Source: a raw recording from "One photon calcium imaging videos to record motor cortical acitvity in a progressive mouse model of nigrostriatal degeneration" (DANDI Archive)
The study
MitoPark mice, which progressively lose nigrostriatal dopamine neurons, and control mice are recorded repeatedly at several ages during a reach-to-grasp task. The authors ask how primary motor cortex (M1) activity and skilled movement relate to declining striatal dopamine.

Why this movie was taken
It is one of many recordings in the longitudinal collection, not chosen for its content. It shows control (non-parkinsonian) mouse ncb1907 at the 20-week age point, freely moving; no reach times are given. Virally delivered CaMKII-GCaMP6f labels excitatory neurons (listed as layer 5 intratelencephalic cells) and brightens as calcium rises. M1 is seen from the side through a prism lens with a head-mounted one-photon microscope. Left: fluorescence, with out-of-focus glow; any blood vessels look dark. Right: same field, local dF/F minus its 25 px blur, zeroed at each pixel's 25th percentile, from -0.2% (black) to +3.0% (white); active neurons appear as bright spots, but vessel edges can also show with motion or width changes. Field-wide changes are removed on the right. The excerpt runs 0 to 59.45 s; 20 Hz raw frames were averaged in sevens (about 0.35 s per frame), blurring fast events. No motion or bleaching correction; scale not recorded; orientation may be rotated or mirrored.

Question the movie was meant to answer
Which M1 sites change in calcium signal during the session, when, and how often, in a control animal?

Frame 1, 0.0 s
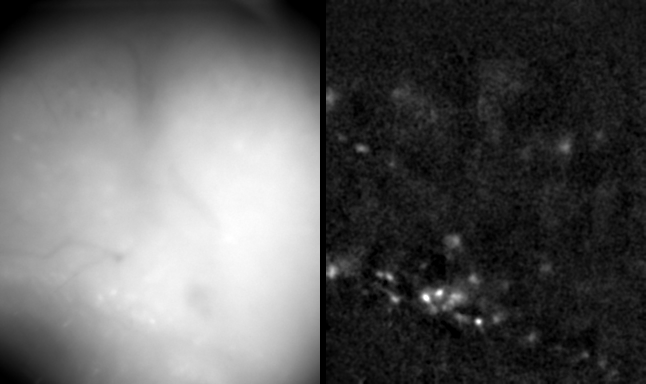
This is primary motor cortex of a control mouse, viewed from the side through a prism, with GCaMP6f in excitatory neurons listed as layer 5 intratelencephalic cells. In other work, such cells project to cortex in both hemispheres and to striatum, where dopamine shapes how their input is used. When they fire, voltage-gated channels admit calcium, GCaMP6f brightens, and the signal fades over hundreds of milliseconds as calcium is cleared. A burst therefore shows as a transient, while single spikes may be missed. The recording asks which sites become active, and how often, when dopamine neurons are not degenerating.

At the start, activity is sparse and unevenly spread. An oblique band of compact spots beside the branching dark vessel is well above its own low baseline, with two adjacent spots strongest, and matching bright points appear in the raw fluorescence, so these are probably somata with raised calcium. Fainter, isolated sites are active elsewhere, and the blurrier ones probably lie out of focus. Most of the field is quiet, although unlabelled or deeper cells would look the same. The band may be a labelled layer, but depth is not marked. The thin streak beside the spots could be a process or a vessel edge. One frame cannot show whether calcium is rising or falling, or link it to reaching.

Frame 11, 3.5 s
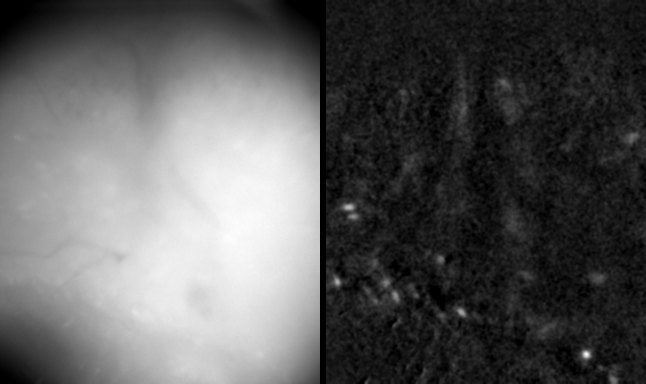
M1 activity first drains away and then passes to other small sets of neurons, instead of rising across the field. The strongest cells beside the branching vessel were already falling: over the first second they lose about half their signal or more, and by 1.7 s one keeps about a third and its neighbour less than a fifth, with the same somata dimming in the raw fluorescence. The number of clearly active sites drops from about 26 to 6 over the same time. Calcium is probably being pumped out of the cytosol as firing subsides. An isolated GCaMP6f spike decays faster than this, so some firing may have tapered on.

Other sites then take over. Two blurrier sites on the opposite side of the field brighten briefly around 0.7-1.0 s. From 2.4 s, a compact site at the far end of the oblique band stays bright through 3.5 s, suggesting repeated firing. An adjacent pair above the vessel, faint at 2.4 s and weaker at 2.8 s, is strong by 3.5 s, its two members rising together.

The faint streak along the large vessel and the ridged edges below the band at 3.5 s probably reflect slight brain movement, so weak band spots there are uncertain.

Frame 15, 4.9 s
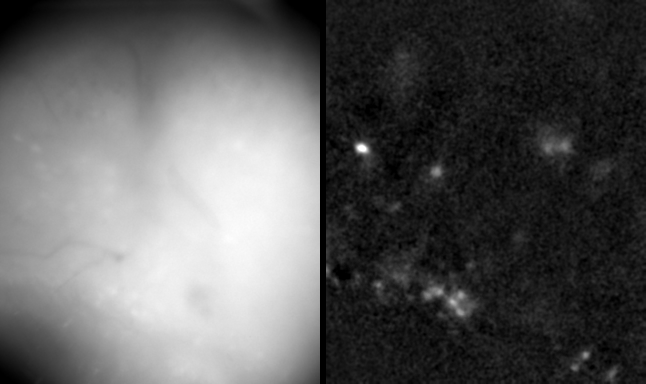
Several M1 neuron groups now rise together while the pair above the branching vessel falls silent, so the active set is changing again. That pair is still bright at 3.8 s, then fades to nothing by 4.9 s, probably as firing stops and calcium is pumped out. From 4.2 s, a tight group in the oblique band brightens and stays up. Its several distinct peaks suggest neighbouring cells, perhaps sharing input, though scattered light blurs their borders.

An isolated cell above the fading pair climbs from faint at 4.2 s to the strongest signal by 4.9 s, and brightens in the raw fluorescence too. One GCaMP6f spike peaks much faster, so spikes probably keep adding calcium. A site nearer the large vessel and a blurry double site beyond it also rise.

The ridged edges are gone by 3.8 s, supporting brief movement. A small tissue shift may still add to band changes, but hardly explains the isolated, stationary cell's rise. No behaviour is shown to link this to reaching.

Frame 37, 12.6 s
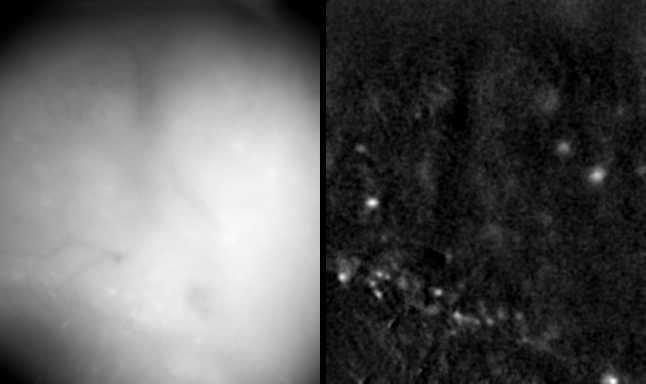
Activity keeps moving between small groups of M1 neurons, and some sites return or stay active longer. The tight band group has largely faded by 6.3 s and the isolated cell above the vessel has lost about half its signal, consistent with firing easing and calcium being cleared. Another band spot is strong at 7.3 and 8.7 s but weak by 10.1 s. From 11.2 s, many small spots light up along the band. They flicker individually, so these neighbours do not behave as one unit.

Across the field, one member of the blurry double site is visible throughout, strongest around 11.2 s, while its partner fades by about 9 s and does not return. The first probably fires repeatedly, since one spike's signal would have decayed. As it weakens by 12.6 s, a separate cell farther toward the far side rises strongly, as does a cell below the original isolated one, which itself faintly reappears.

Ridged edges and vessel-shaped shadows at 7.3 and 12.6 s suggest renewed movement or vessel changes, so weaker band spots remain uncertain. The compact sites away from vessels are more convincing.

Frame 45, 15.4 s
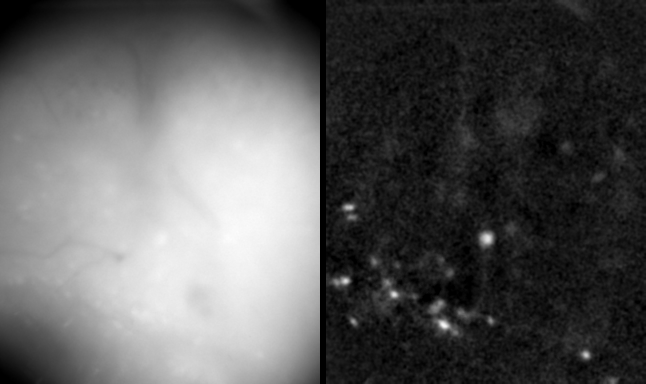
A new M1 neuron becomes the field's steadiest strong source while the cells that dominated at 12.6 s fall quiet. A diffuse glow appears above the band at 12.9 s, and by 14.0 s a round soma stands out there, strengthening through 15.4 s and becoming visible in raw fluorescence. A rise lasting over a second suggests repeated spikes adding calcium faster than it is cleared. The early glow lies slightly off the soma while another cell stays put, so it may come from processes or an out-of-focus neighbour. A faint line from soma toward band could be a dendrite, but is too weak to assign.

Meanwhile, the cell below the original isolated one fades over 12.9-14.3 s, and the strong far-side cell by 15.0 s, as expected when firing slows. The close pair above the vessel, first seen at 3.5 s, flares again at 15.4 s. The band dims in part, then different spots brighten, but vessel-shaped shadows at 14.3 s keep its weaker changes uncertain.

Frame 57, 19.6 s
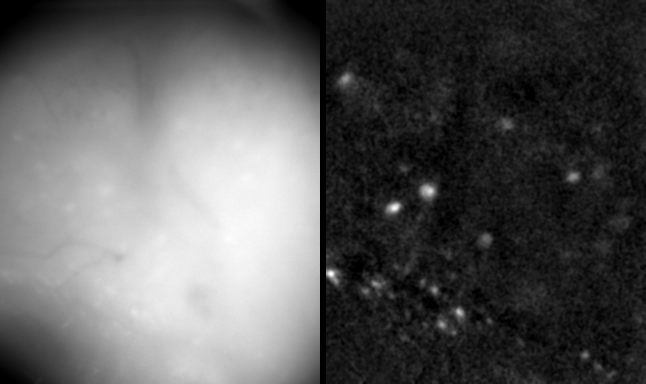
M1 activity widens for about two seconds, drawing in scattered neurons outside the band while the band itself stays active, then passes to another small set. The round soma above the band stays strong through 16.8 s, then dims steadily but is still visible at 19.6 s. That decline is slower than expected after one GCaMP6f spike, so its firing probably tapers off, although a large calcium load could also clear slowly. The faint line below it is lost as it dims, which fits a dendrite but does not prove one.

Three sites flanking and beyond the large vessel appear faintly at about 16.1-16.8 s, are strongest together at 17.5-17.8 s and weaken by 18.9 s. At 17.8 s a band cell that had peaked at 15.7 s and faded fires again within one frame, a cell at the band's near-edge end brightens with it, and the close pair above the vessel flares once more. This overlap could reflect shared input or chance; no behaviour is shown to explain it. By 19.6 s, two neighbouring cells above the branching vessel dominate, while the close pair has gone quiet.

Slight movement shows at 17.8 s, but the band cell stays bright through 18.5 s after it passes. Shifting dark patches leave weaker band changes uncertain.

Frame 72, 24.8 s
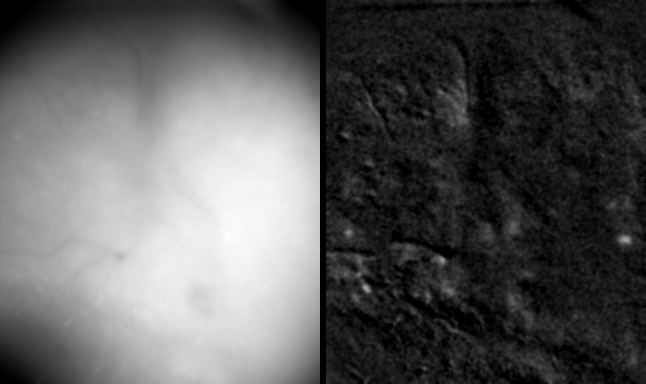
Activity in M1 keeps passing between small neuron groups, until tissue movement at 24.8 s makes most of the map unreliable. Of the two dominant cells above the branching vessel, one dims sharply by 20.3 s while the other stays bright, and both are nearly gone by 21.3 s. Their firing therefore probably ends at different times, even though they peaked together. The round soma above the band keeps fading, with a trace left at 23.1 s, suggesting slow clearance or weak residual firing.

Its neighbour, faint at 21.3 s, peaks at 22.4 s alongside a close pair in the band. All three then decline, one band cell more slowly. At 23.8 s a cell near the large vessel flares, and another appears at the far side. The far-side cell loses about half its signal by 24.5 s and then rises again at 24.8 s, probably a second burst.

By then, paired bright and dark edges line the vessels across the field, so the tissue has probably shifted. Missing spots need not mean silence. The far-side cell's second rise coincides with the shift, but it was active at the same place beforehand, which makes it more convincing than the edges.

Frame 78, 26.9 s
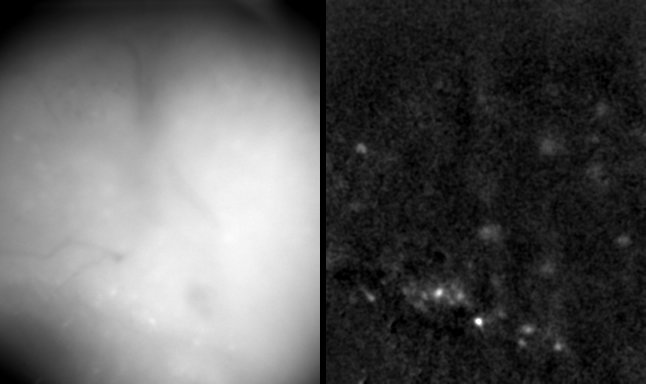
M1 activity shifts from scattered cells to a near-synchronous rise along the oblique band, once the tissue settles. The vessel edges persist through 25.5 s and are gone by 25.9 s, supporting the earlier reading of movement. The far-side cell stays bright until 25.5 s, then declines but remains visible at 26.9 s. A cell beside the large vessel rises at 25.2-25.5 s and also fades slowly, so both probably fire less as calcium is cleared. Two other sites come and go within about a second.

Between 26.2 and 26.9 s the band lights up: first a central cluster, then a very strong cell farther along and three weaker ones beyond it. Matching points in the raw fluorescence and absent vessel edges favour real calcium entry, though a small focus change could add to it. Shared input could recruit these neighbours together. The rise follows the tissue movement by about a second, but without recorded behaviour it cannot be tied to an action.

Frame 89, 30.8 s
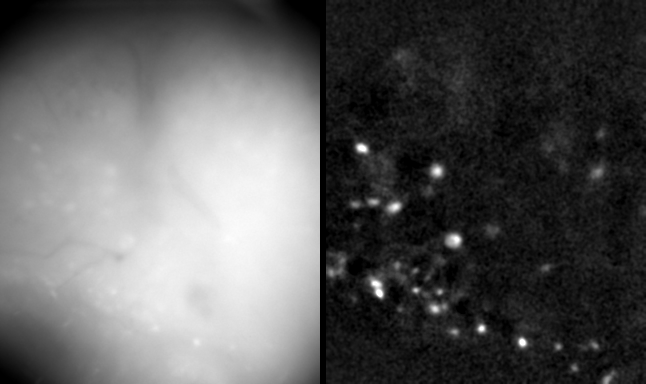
M1 moves from a band-centred rise into wider recruitment, with about 20 sites clearly active at 28.3 s and about 40 at 29.7 s, in the band and above the branching vessel; about 32 are still active at 30.8 s. The band's strongest cell fades by 28.3 s. The central one does not simply hold: its raw signal falls by about half between 27.6 and 29.4 s, then jumps again at 29.7 s, so it probably fires a second burst. Above the vessel, one cell is bright from 27.6 s and fades, a second flares at 29.4 s, and the first fires again with it at 29.7 s; both dim as a third flares at 30.8 s. In a higher pair, the lower member fades while the upper one strengthens. A round soma nearer the band, faint from 28.7 s, brightens sharply from 30.4 s, as does the isolated cell near the field's edge.

Ridged edges at 28.7-29.7 s suggest slight movement, but recruitment had already begun at 28.3 s. Compact spots persist after those edges clear and match raw fluorescence, favouring real calcium entry. Shared cortical or thalamic input could drive this overlap, perhaps during an action, but no behaviour is shown. Staggered onsets argue against a single synchronous burst.

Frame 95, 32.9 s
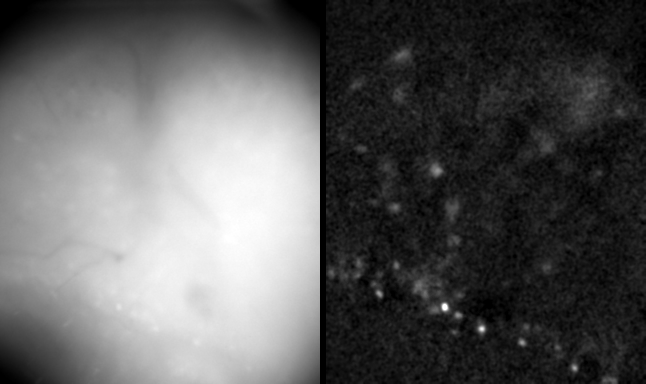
The wide M1 recruitment lasts about another second and then winds down, though not all at once, which suggests individual neurons leave the active set at different times. Some 36 sites are still active at 31.5-31.8 s and about 20 at 32.9 s. The isolated cell near the field's edge and the round soma fade from 31.1-31.5 s, whereas the upper cell of the pair above the vessel keeps its peak until 31.8 s before declining. Fading over more than a second probably reflects tapering spikes or slow clearance of a large calcium load.

Late joiners fill the gap. A central band cell flares at 31.1 s, peaks around 31.8 s and, though slowly falling, is still the strongest at 32.9 s, probably through repeated firing, with a matching point in the raw fluorescence. Another cell farther along the band peaks around 31.5-32.2 s. Blurry sites farther above brighten around 31.8 s, then weaken.

A diffuse streak extends from one fading soma above the branching vessel between 31.1 and 32.2 s and fades alongside it. It could be a dendrite or out-of-focus tissue. The oblique line beside the vessel at 32.2 s is more likely a vessel edge, and the broad far-side glow at 32.9 s could be out-of-focus activity or a blood-flow change.

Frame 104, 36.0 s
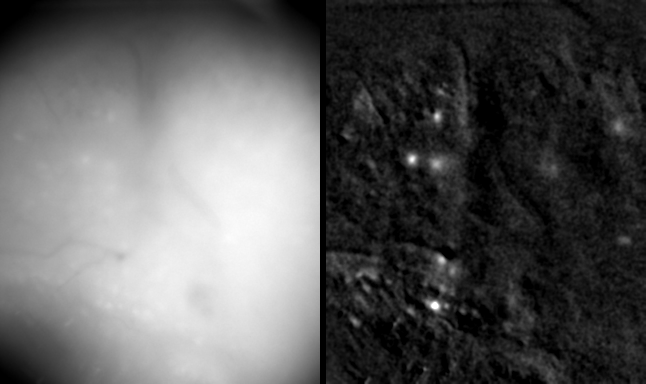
M1 activity moves out of the band and into a small group of neurons well above the branching vessel, as the earlier wide recruitment finishes. The cell that was brightest above the vessel at 32.9 s is nearly gone by 33.9 s, while a cell below it and a blurry site beyond the large vessel rise briefly around 33.6 s, then fade.

The new group starts in sequence. Its upper cell, faint at 33.6 s, persists and strengthens. A second begins as an elongated glow at 33.9 s, becomes a clear soma, peaks near 35.0 s and then eases. A third joins at 35.7 s and is stronger at 36.0 s. The first two match points in the raw fluorescence. Staggered, sustained rises suggest separate spike trains rather than one shared burst; the early glow could be a dendrite or out-of-focus tissue.

The central band cell fades by 35.7 s. The flare at 36.0 s lies slightly beside it, so is probably a neighbour. Vessel edges strengthen from 35.0 s, suggesting movement and making weaker band changes unreliable.

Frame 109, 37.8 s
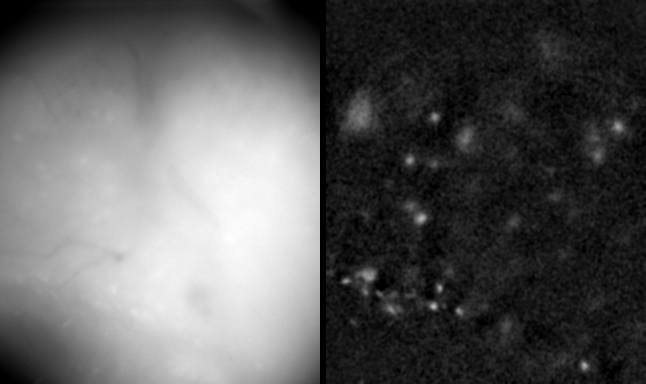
M1 activity passes from the upper group and two neighbouring band cells to more scattered neurons as the tissue settles. The group's third member and its blurrier neighbour strengthen at 36.4 s, hold until 37.1 s, then drop sharply. Its other two members fade more slowly, so spiking probably ends at different times within the group. The band cell that flared at 36.0 s peaks at 36.4 s, stays strong through 36.7 s and then dims; an adjacent cell appears at 36.4 s, peaks around 37.1 s and then also declines.

Beyond the large vessel, one cell rises and falls within about 1.5 s. A far-side cell outlasts it, and dimmer neighbours join from 37.1 s. A close pair above the branching vessel emerges at 37.4 s and is clear by 37.8 s, probably newly firing.

Vessel edges weaken from 36.7 s and are largely gone by 37.8 s, supporting brief movement. Several spots at one end of the band remain, favouring real calcium signals there. The broad upper glow also persists, so is not simply a vessel edge; it could be out-of-focus activity.

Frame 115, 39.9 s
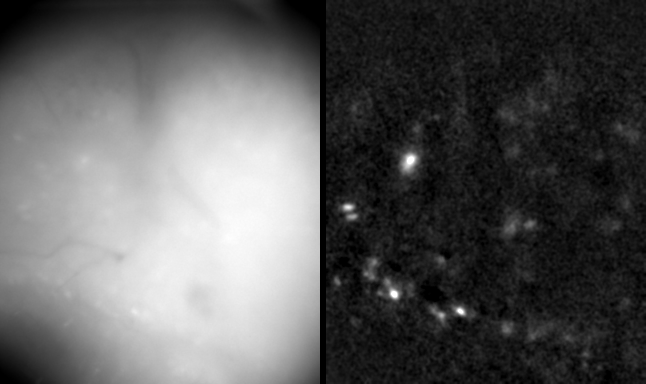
M1 activity narrows to the oblique band as the scattered cells fall quiet, then spreads again to a few neurons outside it. The close pair above the branching vessel and the broad upper glow fade by 38.8 s. That gradual loss fits calcium clearance, perhaps from out-of-focus cells in the glow.

Within the band, one cell bright at 38.1-38.5 s dims as its immediate neighbour brightens at 38.8 s. A second cell farther along, previously dim, flares at the same time. Both peak around 39.2-39.5 s, probably through repeated spikes. Vessel edges flash at 38.1 s but are largely gone by 38.5 s, so movement hardly explains these lasting rises.

Well above the vessel, a cell that stayed faintly active rises abruptly at 39.5 s and is strongest at 39.9 s, also brightening in the raw fluorescence, suggesting a new burst. An edge pair and a blurry double site rise with it, perhaps through shared input. Dark patches beside the band probably reflect vessel or focus changes.

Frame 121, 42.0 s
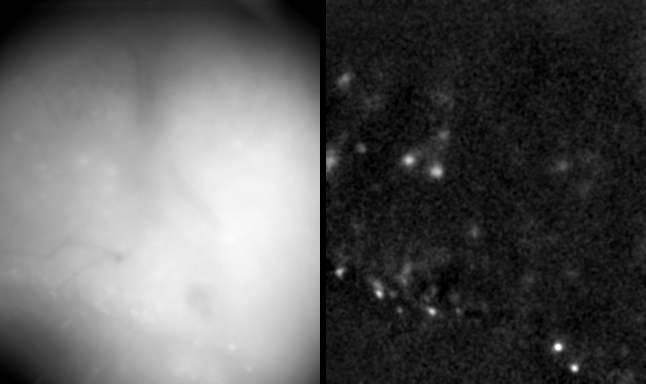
M1 activity passes to a new set of neurons, most clearly a pair of cells at the far end of the oblique band. Both are visible by 40.9 s, and one stays brighter as the two climb to become the strongest signals at 42.0 s, with matching points in the raw fluorescence. A rise lasting over a second suggests continued spiking in each, perhaps from shared input. The two band cells that dominated at 39.9 s dim steadily over the same period, while other band cells brighten from 41.3 s.

The cell that burst well above the vessel declines slowly but remains visible, so its firing probably tapers as calcium clears. Its neighbour, faint at 40.6 s, strengthens until 41.6 s and then levels off, another staggered handover. The edge pair and double site that rose with the burst are lost within about a second, consistent with briefer firing.

Diffuse glow above the band could be out-of-focus activity or vessel change. Faint vessel shadows at 40.9 s suggest slight movement, but the new pair outlasts them.

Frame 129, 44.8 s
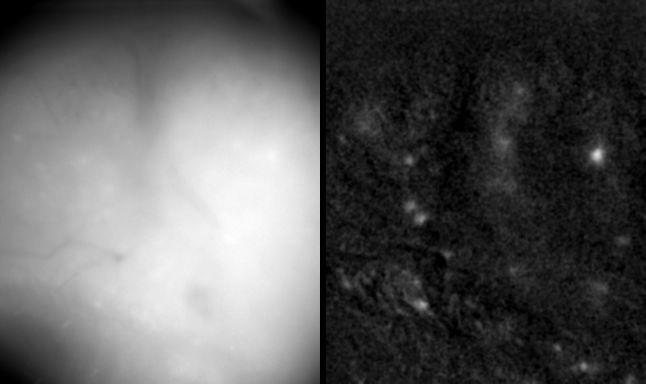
M1 activity thins to its quietest point so far before passing to neurons on the far side and above the branching vessel. The far-end band pair starts to fade after 42.0 s and declines at different rates: by 43.0 s one member has lost about 40% of its raw signal and the other about half, with traces lingering as residual calcium clears. The two cells well above the vessel fade more slowly; one is lost by 44.4 s and the other remains weakly visible, consistent with separately tapering spike trains. By 44.1 s only a handful of sites is clearly active, against about 15 at 42.0 s.

On the far side, one cell is active from 43.0 to 43.7 s and then weakens. Another begins as a blurry rise at 43.4 s and climbs to the strongest signal at 44.8 s, matching a raw-fluorescence point, so repeated spikes probably keep adding calcium. Above the branching vessel, one cell appears by 44.4 s and its neighbour catches up by 44.8 s, another staggered recruitment.

Vessel edges flash at 42.7 s, and the branching vessel's outline and ridged band texture return at 44.4-44.8 s; both suggest movement, leaving weaker band changes uncertain. The elongated glow beside the large vessel appears with a darker vessel strip, so movement or a vessel change could explain it as well as out-of-focus activity.

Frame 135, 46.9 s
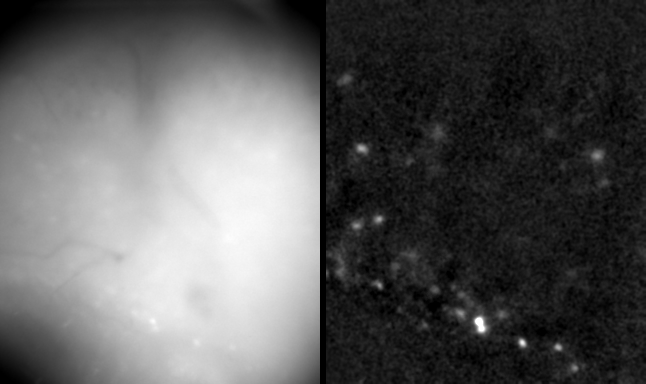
M1 activity drains from the far-side and upper sites, then builds again in the oblique band. The pair above the branching vessel almost vanishes by 45.1 s, as expected after a brief burst, though a focus shift may have sharpened the drop. The far-side cell fades slowly and is still visible at 46.9 s, suggesting tapering spikes.

Nearer the edge, a different cell above the vessel flares at 45.8 s, peaks at 46.2 s and dims as its neighbour rises. Higher up, a diffuse glow becomes a compact soma by 46.5 s.

In the band, one cell rises from 45.8 s, then a close pair jumps to the strongest signal at 46.5 s and holds, with two far-end cells clearer by 46.9 s. Vessel edges at 45.8-46.2 s are gone by 46.5 s, and the raw fluorescence brightens at the same points, favouring real calcium entry. Shared input could recruit these staggered neighbours.

The elongated glow fades by 46.2 s although vessel edges return, so movement alone explains it less well.

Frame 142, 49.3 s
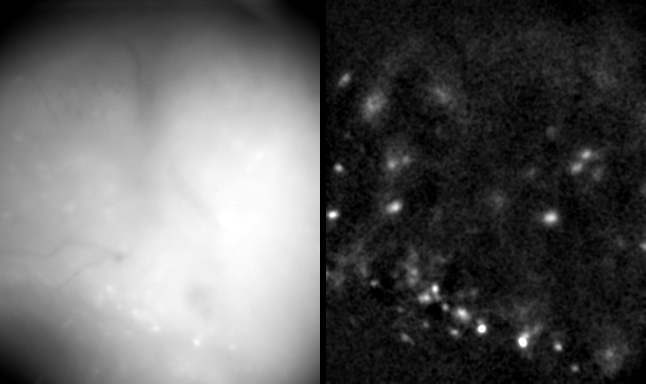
M1 activity broadens from a few band cells into another wide, staggered recruitment, from about 18 clearly active sites at 47.6 s to about 34 by 49.3 s. The close band pair separates: one member is weak by 48.3 s while the other stays bright, so these neighbours probably have different spike trains. Two cells farther along the band are strong at 47.6-48.3 s and then fade, whereas the cell between them and the pair, dim at 47.6 s, climbs to the band's strongest signal by 49.0 s. Other band cells join by 48.3 s and again at 49.0-49.3 s.

Outside the band, the pair above the branching vessel fades by 47.6 s. A far-side cell then rises steadily from 48.3 s, suggesting repeated spikes, and a nearby double site stays active. Near the opposite edge, one cell peaks around 48.6-49.0 s as another strengthens; a further soma appears at 49.0 s.

The raw fluorescence of the whole field also climbs by more than 2% from 46.2 s, evenly across regions. Out-of-focus neurons and neuropil may be joining, though blood volume or light level could contribute. For the compact sites, matching raw points and the lack of field-wide vessel edges favour calcium entry. Shared input could drive the overlap, while dark patches leave weak band changes uncertain.

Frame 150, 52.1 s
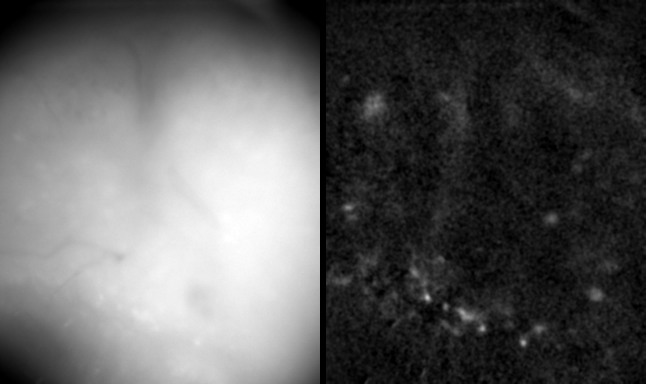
The wide M1 recruitment peaks around 49.7 s, with about 40 sites active, and then collapses over roughly two seconds, the strongest cells outside the band tending to drop first. Most sites above the branching vessel and the far-side double site drop by 50.4 s, as expected when brief firing ends and calcium is cleared. Strong band cells follow within about half a second, so the difference is small. The nearby far-side cell fades more slowly and is still faint at 52.1 s, as is a diffuse upper site, suggesting tapering spikes or a larger calcium load. The field-wide raw brightening peaks with the recruitment and then recedes in part, consistent with a shared population signal.

One member of the band's central cluster runs against the decline. It has been rising since 49.0 s, is strongest at 50.7 s and then dims, so it probably fires on after its neighbours ease. A cell near the edge also rebounds briefly at 50.7 s. If shared input drove the recruitment, its withdrawal did not silence every cell together.

At 52.1 s, a small far-side site strengthens, possibly newly firing. The pale strip along the large vessel and ridged band texture suggest movement or vessel change, so the last weak band changes are uncertain.

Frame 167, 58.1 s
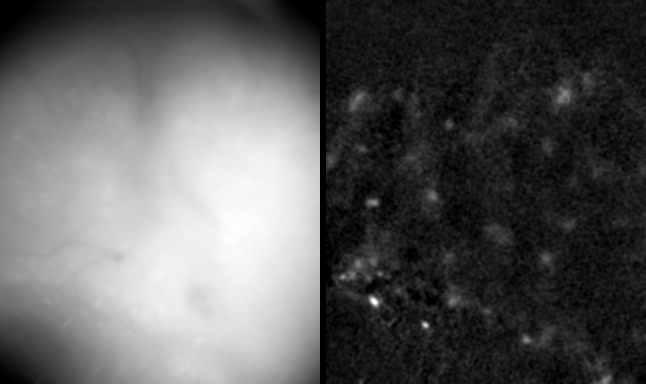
M1 activity first concentrates in the oblique band, then empties out of it and restarts by 58.1 s as another scattered recruitment with different leading cells. By 53.2-54.2 s many small band spots are active. One climbs from faint at 53.2 s to its peak around 54.9-55.6 s, then is gone by 57.0 s, probably a spike train that ends and lets calcium clear.

The edge pair, faint at 54.2 s, is already strong at 54.9 s and is joined by a cell above the branching vessel. Vessel edges cross the field only at 55.3 s and are gone by 56.0 s while these cells stay bright, so they began firing before the movement and are not products of it. The two spots of the pair have risen together each time they flared, so they may be parts of one neuron or two cells sharing input. The pair is almost lost at 57.0 s, when the isolated upper cell has just flared again (56.7 s).

At 57.4 s the band is almost silent. At 58.1 s two other band spots dominate, and dimmer sites appear on both sides of the large vessel. Shared input could drive this overlap, but the blurry sites may be out-of-focus activity, and dark patches leave weak band changes uncertain.

